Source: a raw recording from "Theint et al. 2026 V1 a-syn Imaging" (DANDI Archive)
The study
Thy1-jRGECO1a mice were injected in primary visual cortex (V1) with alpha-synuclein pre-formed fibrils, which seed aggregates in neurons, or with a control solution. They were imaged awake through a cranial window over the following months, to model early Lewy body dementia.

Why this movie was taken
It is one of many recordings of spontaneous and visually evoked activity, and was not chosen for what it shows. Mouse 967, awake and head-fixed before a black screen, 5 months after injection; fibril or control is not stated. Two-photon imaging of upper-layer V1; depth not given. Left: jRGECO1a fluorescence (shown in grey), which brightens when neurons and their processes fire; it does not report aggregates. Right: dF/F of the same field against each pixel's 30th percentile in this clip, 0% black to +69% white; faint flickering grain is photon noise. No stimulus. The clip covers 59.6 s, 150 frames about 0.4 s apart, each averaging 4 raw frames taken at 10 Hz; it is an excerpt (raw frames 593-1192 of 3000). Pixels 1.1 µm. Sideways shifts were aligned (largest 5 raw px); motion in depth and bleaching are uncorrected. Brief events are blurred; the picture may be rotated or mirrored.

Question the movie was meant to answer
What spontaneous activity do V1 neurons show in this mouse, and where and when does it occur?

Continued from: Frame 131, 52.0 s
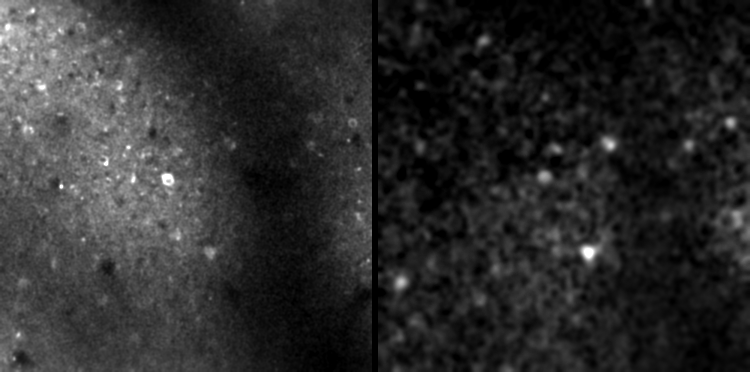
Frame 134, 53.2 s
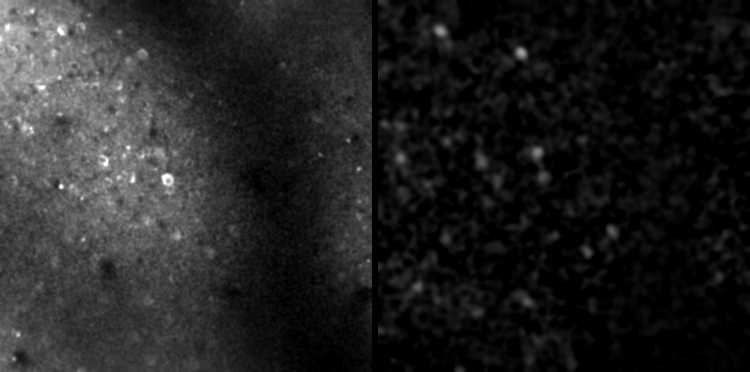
V1 activity subsides after the brief shift toward the shadow, then resumes in a different, modestly active set of neuron-rich-area cells. The soma that flared at the shadow's edge loses nearly all its signal by 52.4 s, as a short burst and a fast sensor would produce. The ring across the shadow outlasts it through 52.4 s, when a far-margin site sharpens and a cell at the field's border also flares. Both shadow-side sites are weak by 52.8 s, when a single soma near the field's opposite edge flares before fading.

At 53.2 s two separated somata in the upper neuron-rich area become the strongest transients, and a soma beside the conspicuous ring also rises. Diffuse signal is very low, so these cells probably fire on more selective input than a broad neuropil wave. The conspicuous ring itself stays modestly raised throughout, suggesting weak firing or altered focus. Another ring opens into a clearer outline at 53.2 s, so a depth shift could also help reveal the newcomers.

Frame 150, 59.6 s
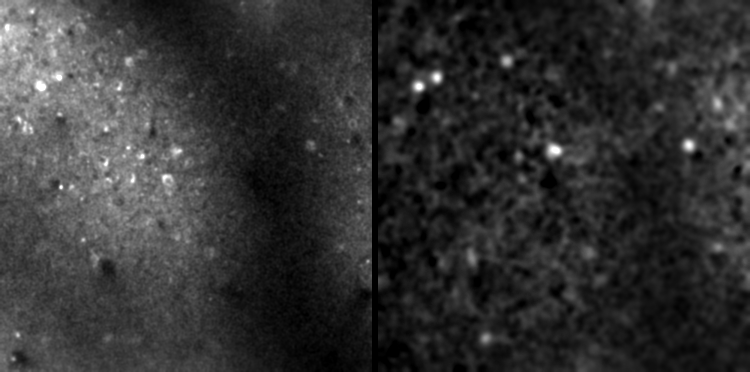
V1 drops to near silence twice and ends in a broad rise that mixes recurring cells with new ones. The two upper somata of 53.2 s peak at 53.6 s and have faded by 54.4 s. By 54.8 s a neuron-rich-area soma flares amid a diffuse rise that lasts to 55.6 s, with a second cell alongside. The soma is as bright at 56.0 s as before and still bright at 56.4 s, after the diffuse signal has nearly vanished, so its firing outlasts the shared input. Almost nothing is raised at 57.6 s. At 58.0 s a cell beyond the conspicuous ring flares, and by 58.4 s it and one of the 53.6 s cells are active against low diffuse signal.

The soma of 54.8–56.4 s fires again at 59.2 s, when the diffuse signal is at baseline, so its activity precedes the final broad rise. At 59.6 s it is joined by a close neighbour faint at 56.4 s, a cell beside the conspicuous ring and one across the shadow. Shared input could link them. However, diffuse signal reaches into the shadow, where it is larger than in the neuron-rich area, and puncta across the shadow are at their dimmest, so depth motion probably exaggerates this apparent synchrony, and the clip ends before any decay can test it. Overall, sparse, staggered firing with uneven participation is the better-supported pattern.

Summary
Upper-layer V1 pyramidal neurons receive recurrent, thalamic and arousal-related input. When they spike, calcium enters and jRGECO1a brightens; in V1 of Thy1-jRGECO1a mice it loses half its signal in about 0.11–0.18 s once firing stops [PMC6181368]. One-frame transients therefore fit short bursts, and longer ones probably mean continued firing. The haze between somata probably reports mixed axons and dendrites.

The field began quiet, then small, changing sets of cells fired, with diffuse rises near 2.0 and 6.0 s that each faded within about a second. Strong single-cell transients followed, as at 8.4, 9.2, 14.8, 16.0 and 18.4 s, separated by near-silence. At 27.2 s two cells of one local row fired together with little haze. From then until about 54 s roughly seven sites were active per frame, against about four before, partly because some cells fired in long or repeated bouts: one in the row at 30–34.4 s, another through 46.0–49.2 s. Neuron-rich-area cells were recruited together at 40.8–43.2 s.

The field fell nearly silent at 57.6 s, and at 59.6 s several somata and diffuse signal rose together. At 45.2 and 59.6 s steady puncta across the shadow also dimmed, so tissue motion in depth probably contributes there. For most of the clip, especially before about 37 s, the fixed pattern barely changed.

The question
The movie largely answers this for its one minute. Spontaneous activity is mostly sparse, staggered and unevenly shared: strong transients occur in single somata or small groups, most often in the neuron-rich area, but also beside and across the shadow, where weaker signal may hide some firing. Ten of about 85 detected sites account for roughly two-fifths of the active moments. Firing occurs throughout, with lulls near 3.2–4.0, 7.2, 17.2, 36.8 and 56.4–57.6 s, and is densest between about 27 and 54 s.

The number of cells active at once never exceeds what independently shifted traces give, and mean pairwise correlation is only slightly above chance. Broader recruitment near 6.0, 43.2, 45.2 and 59.6 s may still reflect shared input. Spike counts, behavioural drive and any fibril effect cannot be determined.

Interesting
1. The two end cells of the row near the conspicuous ring are active together at 9.6, 27.2 and 28.8 s, more often than shifted timing predicts, suggesting shared input or coupling. By contrast, the neighbours seen together at 45.6 and 59.6 s do not co-fire above chance. I am moderately sure of the first result, because the pair was picked out after the fact. The full recording could test it with all pairs compared; paired recordings or single-cell optogenetics could test a connection.

2. Somatic firing and diffuse signal can separate: cells stay bright at 27.2, 34.4, 51.2, 56.4 and 59.2 s while the haze is low, and across the clip the two are only weakly related. Selective or local drive may suffice without a broad input wave. I am fairly sure, although depth motion and blood volume can alter the haze. Volumetric imaging with a structural marker, pupil and running records, and axon-targeted sensors would help.

3. The conspicuous ring cell stays bright with little dF/F, and its modest changes largely follow the brightness of the whole field. It may express more sensor or hold high resting calcium; a stable elevation would be hidden by its own baseline. Its steady brightness is clear, but the cause is a guess. Lifetime imaging of a suitable calcium sensor, or a co-expressed reference protein plus electrophysiology, could separate these.

